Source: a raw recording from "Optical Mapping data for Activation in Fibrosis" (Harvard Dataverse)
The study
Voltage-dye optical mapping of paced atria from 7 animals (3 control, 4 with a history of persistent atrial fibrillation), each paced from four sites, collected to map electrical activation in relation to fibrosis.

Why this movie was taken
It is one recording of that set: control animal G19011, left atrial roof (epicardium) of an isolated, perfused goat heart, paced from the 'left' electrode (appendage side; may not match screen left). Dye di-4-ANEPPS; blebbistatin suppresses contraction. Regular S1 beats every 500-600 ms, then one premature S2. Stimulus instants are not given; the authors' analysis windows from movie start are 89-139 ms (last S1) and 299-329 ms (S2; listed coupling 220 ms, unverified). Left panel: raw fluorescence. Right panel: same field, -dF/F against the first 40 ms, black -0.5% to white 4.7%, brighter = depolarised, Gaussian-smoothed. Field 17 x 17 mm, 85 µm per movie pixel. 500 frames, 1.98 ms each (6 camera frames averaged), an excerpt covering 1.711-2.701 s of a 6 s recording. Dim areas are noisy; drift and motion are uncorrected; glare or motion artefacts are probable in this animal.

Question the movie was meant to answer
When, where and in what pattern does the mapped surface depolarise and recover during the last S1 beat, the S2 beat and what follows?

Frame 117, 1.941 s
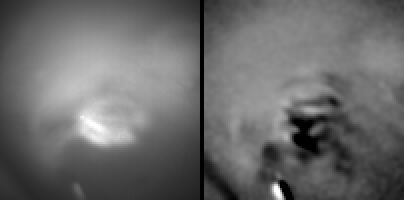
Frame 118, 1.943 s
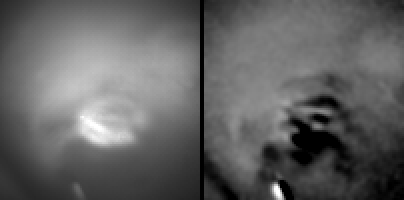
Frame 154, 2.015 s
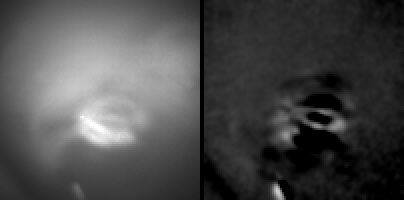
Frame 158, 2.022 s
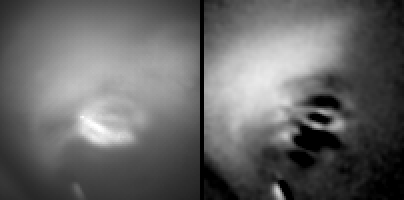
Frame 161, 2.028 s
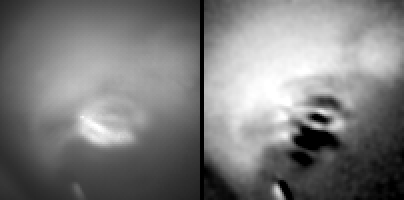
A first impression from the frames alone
Premature S2 slows only in some directions. Notes' measurements: the delay from the first band to the far patch is the same in S1 and S2 (7.7 vs 7.8 ms). The delay to the limb grows from 3.6 to 5.4 ms, and muscle in other off-axis places is about 1 ms late. At 2.020 s the S2 band also looks more confined to its long axis than the S1 band at 1.810 s. Established: early beats meet partly inactivated sodium channels, and conduction margin can differ with fibre direction. Inference: prematurity is increasing anisotropy in a control atrium before any overall slowing or block. A small change in where or how fast deeper muscle surfaces could give the same pattern. The effect is close to one 2 ms frame.

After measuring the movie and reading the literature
Early beat arrives late beside the first band
In this one healthy goat atrium, a premature beat ran along the first-activated muscle band as fast as the regular beat but reached tissue on either side 1-2 ms later; the delay is real in this movie, did not repeat in the same form in two other healthy hearts, and its cause is untested.

The tests that would settle the cause (unbinned frames, other pacing sites, histology, a view of the inner wall) cannot be run here, and the nearest test that could be run, repetition in other control hearts, came out against generality: 0 of 2 show the same band-aligned delay.

Within this movie the delay is real. The left atrial roof is first excited in a slanting band. On the last regular beat and on the premature beat about 210 ms later, the wave runs along the band to a far patch and spreads sideways over the outer roof and a limb beside the glare. In the single S1-S2 pair, 3 of 3 places along the band keep their timing (far patch 7.50 and 7.67 ms) and 7 of 7 off-axis places are later by 0.5-2.0 ms (limb 2.01 and 3.42). Five ways of timing agree. The effect is below one frame, but frame phase and the residual tail explain at most 0.08 ms and tissue shift about 0.06. The first-millisecond zone contracts from about 35 to 22 mm2, though the field edge cuts it in both beats.

The meaning is less secure. Along-band speed stays near 1.0 m/s, recovery is incomplete, and a later beat crosses the same strip at 0.38 m/s, so across-band is a slow direction. A selective cross-band delay is therefore plausible. But S1 and S2 appear to cross that strip at 1.8 and 1.2 m/s. Simulating true slow crossing with blur and frame averaging does not give such speeds, and the top edge lights almost at once. Part of the surface arrival must reflect a broad early zone, off-field input or deeper muscle, and S2 may have changed that instead. Upstroke shape leans against a deep leading wave, but frames are coarse. An increase in anisotropy is not measured, and 'before any overall slowing' is wrong: whole-field apparent speed falls from 1.59 to 1.20 m/s.

Elsewhere, G19009 barely changes near 180 ms. G19008 has a smaller early zone, but its source moves and its delay grows more along than across the early axis. The AF animals are patchy, negligible or massively slowed.

The source paper, the nearest one opened, counts tissue below 0.2 m/s and finds no change in controls; here that area is zero, so it neither reports nor contradicts this. It cites selective transverse slowing and raised S2 anisotropy in control goats as known, and another paper repeats the general statement. What remains is one small, carefully measured example in one heart, with sodium-channel cause, fibre alignment and depth all untested.

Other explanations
1. Changed intramural route or separate arrival from deeper or off-field muscle (about 27%). For: apparent cross-band speed above 1.1 m/s that blur cannot make; plateau at the top edge; early zone touches the left edge. Against: early-zone centroid within 1 ms-level contours at 0.5 ms moves only about 2 pixels; upstroke level at maximum slope is, in 9 of 9 regions, lower in S1/S2 than in the later beat, which if anything suggests a surface-led wave (index read from general knowledge, 2 ms frames coarse).
2. Smaller captured or near-synchronous zone in S2, then ordinary spread (about 25%). For: early area falls 34.6 to 22.0 mm2; long axis expands at about 3 m/s, too fast for propagation (inferred); G19008's early zone also shrinks. Against: delay keeps growing down the limb, 1.4 to 2.0 ms. Electrode position unknown.
3. Artefact of frame phase, averaging, residual tail, motion or glare (about 3%). Against: null 0.08 ms or less, shift 0.06 ms, simulated camera phase 0.1 ms or less, five measures agree.
4. Uniform slowing with path length: excluded; the far patch gains 0.17 ms at 7.5 ms, the limb 1.4 at 2 ms.
5. Regional refractoriness, not direction: residual depolarisation correlates 0.36 with delay and is high at lower left; may contribute, counted with the main explanation.

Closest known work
Nearest opened: PMC8496790 (read in full), the same recordings; it describes transverse-only slowing and control-goat S2 anisotropy rise as prior work but does not report it in its own data. Left as new: only one measured example in this heart.
PMC7074567 (opened, passages): states premature atrial beats slow mainly transversely, and finds more endo-epicardial asynchrony; human right atrium, two-sided electrodes; supports main explanation and rival 1.
PMC12945830 (opened, passages): separate longitudinal and transverse restitution by S1S2 in human atria; compares patient groups.
PMC6506689 (opened, passages): one activation map estimates longitudinal/transverse speed less well than two or three.
PMC4729779 (Angel 2015) and PMC7496276 (Starreveld 2020): tried, not open; known only as cited in PMC8496790.
PMC11632273: abstract opening only; S1/S2, anisotropy and fractionated potentials.
Spach 1982: cited in PMC8496790, not opened.

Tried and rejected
Motion/glare shift, frame phase and residual tail, optical blur plus 6-frame averaging as source of the fast cross-band speed, uniform path-length scaling. Area below 0.2 m/s: zero in all three beats of this movie. Visual impression after a check that G19008 repeats the pattern: withdrawn, its delays align the other way. Propagation-axis bins in other animals not decisive. Not run: G19004 (five-movie limit); other pacing sites, unbinned frames and histology not available.

